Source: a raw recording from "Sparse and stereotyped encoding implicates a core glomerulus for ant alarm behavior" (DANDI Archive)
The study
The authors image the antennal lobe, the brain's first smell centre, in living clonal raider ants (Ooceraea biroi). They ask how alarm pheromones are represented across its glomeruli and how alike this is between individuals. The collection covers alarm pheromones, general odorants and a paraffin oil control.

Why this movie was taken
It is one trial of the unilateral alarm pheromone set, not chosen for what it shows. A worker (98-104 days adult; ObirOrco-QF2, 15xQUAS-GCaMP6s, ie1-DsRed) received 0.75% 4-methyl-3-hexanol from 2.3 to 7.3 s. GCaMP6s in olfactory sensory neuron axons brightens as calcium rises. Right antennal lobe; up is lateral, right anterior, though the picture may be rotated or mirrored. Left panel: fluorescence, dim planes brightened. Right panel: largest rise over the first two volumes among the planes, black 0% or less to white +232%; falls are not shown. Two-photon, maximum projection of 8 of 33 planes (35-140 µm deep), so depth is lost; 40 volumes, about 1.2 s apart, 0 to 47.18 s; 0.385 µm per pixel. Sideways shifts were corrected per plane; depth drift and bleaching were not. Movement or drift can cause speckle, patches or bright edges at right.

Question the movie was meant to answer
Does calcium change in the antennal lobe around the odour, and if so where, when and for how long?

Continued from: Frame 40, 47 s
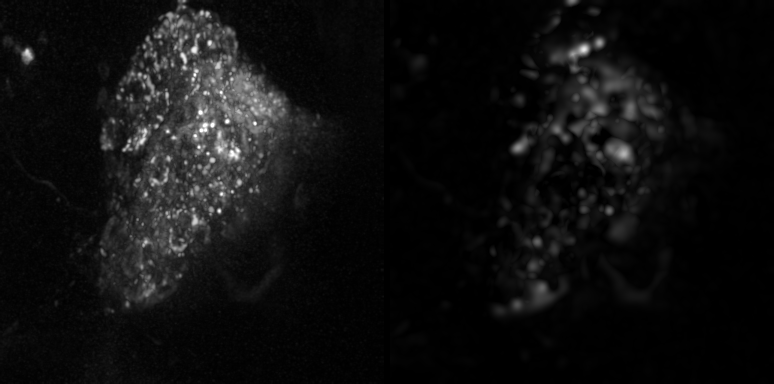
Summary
Olfactory sensory neurons send their axons from the antenna to glomeruli in the lobe. Odour-driven spikes should let calcium into their terminals, brightening GCaMP6s in particular glomeruli. At 0 s the resting axons form dense puncta, some arranged as rings, with few rises. The brain probably began shifting in depth by about 1 s, before the odour arrived, and shifted sharply at 2 s. One mid-lobe patch, overlapping an especially bright ring, brightened from 4 to 7 s, during the odour, while the tissue moved progressively away from rest. It nearly vanished at 8 s, as the tissue swung back.

Widespread rises then recurred without odour, notably around 13, 25-27, 33 and 41-46 s. They coincided with rearranged puncta, broken marginal rings and changes in structures outside the lobe. Most collapsed as the resting anatomy returned, around 15, 28-30, 35 and 39 s. The pattern at 25-27 s was repeated almost exactly, in the same order, at 45-46 s. By 47 s the brain had moved only partway back, and several rises remained. Displacement explains most of this better than firing.

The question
This movie does not answer the question clearly; at best it gives a weak partial hint. The mid-lobe patch at 4-7 s is the best candidate, with a row of spots near the broad end second. However, the patch grew and faded with movement, and it returned without odour at the same place, to within about 1 µm, faintly at 10 and 12 s and at comparable strength at 13, 19, 23, 25-27, 33 and 44-46 s. After the odour, its strength followed how far the lobe had left its resting anatomy (correlation about 0.8). Both candidates were somewhat stronger during the odour than tissue position predicts, but so was much of the lobe, which bleaching or imperfect matching could explain. At 30, 35 and 39 s, near the resting depth, the axons showed little rise, so strong, lasting, widespread activation is unlikely. A brief or modest response could be hidden, and decreases are not shown. Where, when and how long the axons responded therefore remain unresolved.

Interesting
1. Several glomeruli appear as rings at 0 s, with brighter rims than centres. Sensory terminals may crowd the rim, leaving the core to other neurons. I am moderately sure of the rings, less of the cause. Co-labelling presynaptic sites and projection neurons in fixed lobes would test this.

2. One mid-lobe ring is far brighter than its neighbours at rest, and the recurring patch overlaps it, so the best odour candidate lies where displacement can most easily mimic a rise. The ring could have denser axons, more GCaMP6s or higher resting calcium. The brightness is clear, the cause unknown. Antibody staining for GCaMP and axons, plus live imaging while blocking spikes, could separate these.

3. The brain revisits similar depths, while a structure outside the lobe switches between a curve and strips. Haemolymph pumping or muscle contraction could drive this. I am fairly confident of movement, but guessing its source. Fast imaging with a calcium-insensitive marker, alongside body video and local muscle block, would test it.

